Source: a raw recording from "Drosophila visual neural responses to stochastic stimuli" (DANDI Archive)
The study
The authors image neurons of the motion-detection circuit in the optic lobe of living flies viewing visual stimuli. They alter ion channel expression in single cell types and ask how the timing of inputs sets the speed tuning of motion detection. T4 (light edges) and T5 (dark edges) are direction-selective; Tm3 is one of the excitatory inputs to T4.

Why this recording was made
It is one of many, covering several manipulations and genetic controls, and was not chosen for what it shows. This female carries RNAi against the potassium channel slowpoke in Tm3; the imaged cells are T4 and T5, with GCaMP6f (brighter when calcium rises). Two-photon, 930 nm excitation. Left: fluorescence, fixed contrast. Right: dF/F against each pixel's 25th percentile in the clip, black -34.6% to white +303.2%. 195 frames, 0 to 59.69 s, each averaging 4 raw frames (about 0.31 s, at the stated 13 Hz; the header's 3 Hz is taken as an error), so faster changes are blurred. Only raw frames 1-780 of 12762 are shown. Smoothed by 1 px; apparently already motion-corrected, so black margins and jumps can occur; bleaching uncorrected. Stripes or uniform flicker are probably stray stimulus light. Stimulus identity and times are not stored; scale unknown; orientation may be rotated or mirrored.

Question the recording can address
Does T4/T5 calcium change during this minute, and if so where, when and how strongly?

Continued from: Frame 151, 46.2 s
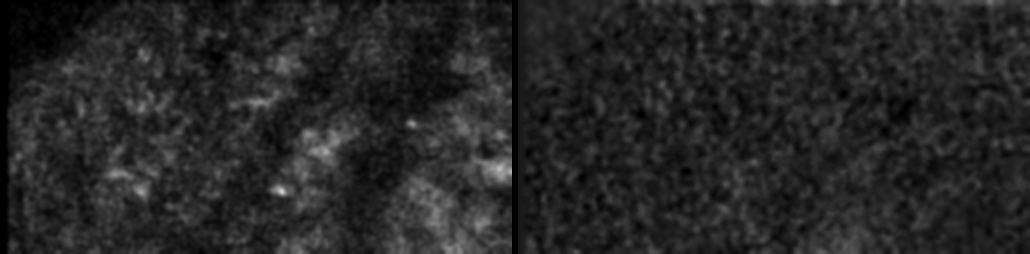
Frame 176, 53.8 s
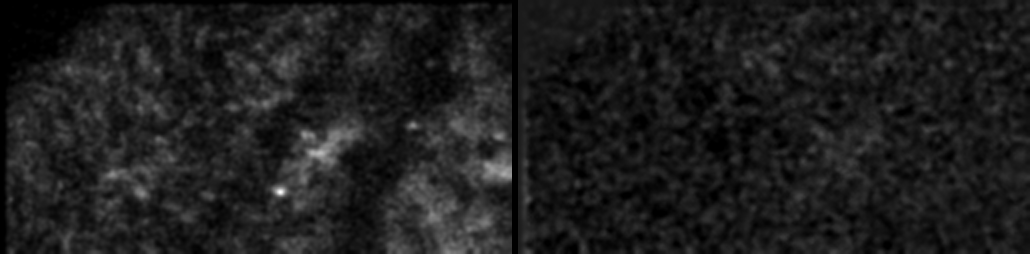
The T4/T5 neurites stay near resting calcium until about 51 s, extending the quiet period to more than ten seconds; then two groups show activity. The branched neurites in the bright patch beside the weakly labelled band, probably the group that rose around 27-32 s, gain a faint, diffuse dF/F by 51.4 s, with somewhat brighter GCaMP6f fluorescence. The signal is still present at 52.6 s and weaker at 53.8 s. Weak drive shared across several branches would fit, though a small depth change could produce part of it.

A second, stronger response appears in a forked neurite with a spot beside it. Spot and fork match the looped neurite of 6.5-9 s in place and outline, so the same neurite has probably become active again after more than forty seconds. It is at baseline at 51.4 s, near 100% at the spot by 52.0 s, strongest at 52.6 s and still about 40% at 53.8 s, weaker and briefer than before. Such a confined rise suggests calcium entry into one cell's branches followed by clearance over about a second. Stray light from the display stays low and steady, so no brightness change triggers it. A slight tissue shift at 52.6 s might exaggerate it, but most other structures do not change with it.

The haze beside the brighter region disappears by 48.6 s, so it was not a sustained response.

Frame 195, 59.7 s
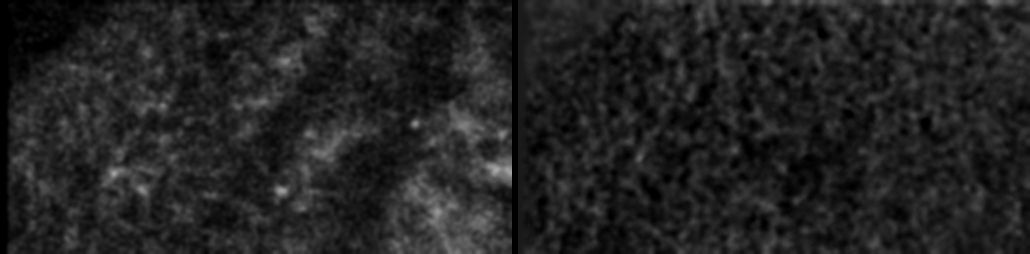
The T4/T5 population ends the minute close to resting calcium, with one brief local exception. The branched neurites beside the weakly labelled band keep a faint dF/F at 54.8 s, then return almost to baseline by 55.7 s while still visible in GCaMP6f fluorescence, which favours weak drive ending.

A compact spot beyond the tip of the hook's straight stretch then switches on. It is at baseline at 56.0 s, at about 115% by 56.3 s, grows to 170% by 57.5 s and has nearly vanished one frame later, at 57.8 s. More than a second of growing signal suits calcium entry into one varicosity better than a passing flicker, but the abrupt loss is faster than GCaMP6f usually decays, and curved outlines at 56.6 s indicate tissue movement, so a neurite crossing focus could have set its start and end. Dimming of the branches and the persistently bright spot at 59.7 s probably reflects a small depth change.

Across the minute, strong responses were local and mostly confined to the first 38 s, while the brighter region, apart from one patch that doubled around 6-8 s, never responded strongly. Stray light rose and fell twice, but most of this activity did not repeat with it. Without stimulus times or a matched control, this pattern cannot be attributed to slowpoke loss.

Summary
T4 and T5 neurons compute local motion direction from light and dark edges respectively, by combining differently delayed inputs from neighbouring visual points. Tm3 excites T4, so slowpoke loss there could alter input timing, but Tm3 was not imaged. GCaMP6f reports T4/T5 calcium, which rises when depolarisation opens calcium channels and falls as pumps and exchangers clear it.

Calcium began near baseline and rose at the outer margin, peaking near 140% at about 3.4 s, with a first deep cluster at 3-5 s. Activity then moved among neurites beside the weakly labelled band: a looped neurite (6.5-9 s), a swollen group (peak 10.2 s) and a hook (from about 11 s, peak 14-15 s). A second cluster nearer the field's edge was raised from about 7 s. A compact spot near the margin stayed strongly active from 16.6 to 20.6 s and returned near 25 s, and a branched patch rose near 20 s and again around 25-32 s. Field-edge neurites were active from about 8 to 37 s. Most signals had faded by 38 s, leaving brief events, including the looped neurite again at 52-53 s.

Stray light, probably from the display, rose from about 9 to 14 s, fell from 20 to 25 s and repeated about 24 s later. Four other flies showed the same course. In three of them, one a genetic control, T4/T5 bursts cluster at these transitions; here most activity does not.

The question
The movie answers this partly. T4/T5 calcium does change, locally and mainly in the broad region within the first 38 s. The clearest evidence is the looped neurite at 8.0 s, the swollen group at 10.2 s, the hook at 16.0 s and the compact spot at 17.8 s, each raised in fluorescence and dF/F. The compact spot averaged about 450% above baseline at 18.8 s with its centre at the display limit, so its peak was higher; the branched patch at 27.4 s averaged about 70%. The brighter region showed one patch that doubled around 6-8 s, and at 59.7 s dF/F was almost flat everywhere. Branched neurites beside the band came into view between 6 and 10 s and stayed, so a depth change overlaps the activity then. T4 cannot be separated from T5, and nothing can be attributed to slowpoke loss; two other knockdown flies gave ordinary brief bursts.

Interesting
Neighbouring neurites took over from one another between 7 and 13 s. They could belong to cells serving successive visual positions, be branches of one cell, or be revealed in turn as the focal plane changed. The swollen group had already been active weakly in the first five seconds and the looped neurite returned at 52 s, so both can respond more than once. I am fairly sure of the sequence, not its cause. Sparse labelling with logged moving edges and volumetric imaging would test it.

Calcium in the compact spot and hook stayed high for seconds, longer than GCaMP6f decay alone explains and longer than most bursts in the three other responding flies. This suggests continued calcium entry, from synaptic drive, spontaneous activity or slow local clearance. I am moderately sure, since focus shifts contribute. A calcium-insensitive marker plus voltage imaging would help separate these.

The brighter region barely responded, and the whole field quietened after 38 s. The other flies also have a bright, less responsive region, so this is probably not particular to this fly; cell bodies are one candidate. The quiet is unlikely to be a stimulus pause, because stray light went through its second rise and fall, with bursts in other flies. Adaptation, a stimulus these cells do not prefer, depth drift or bleaching remain possible. Logged stimuli in all directions, a dark baseline and the remaining raw frames would test this.

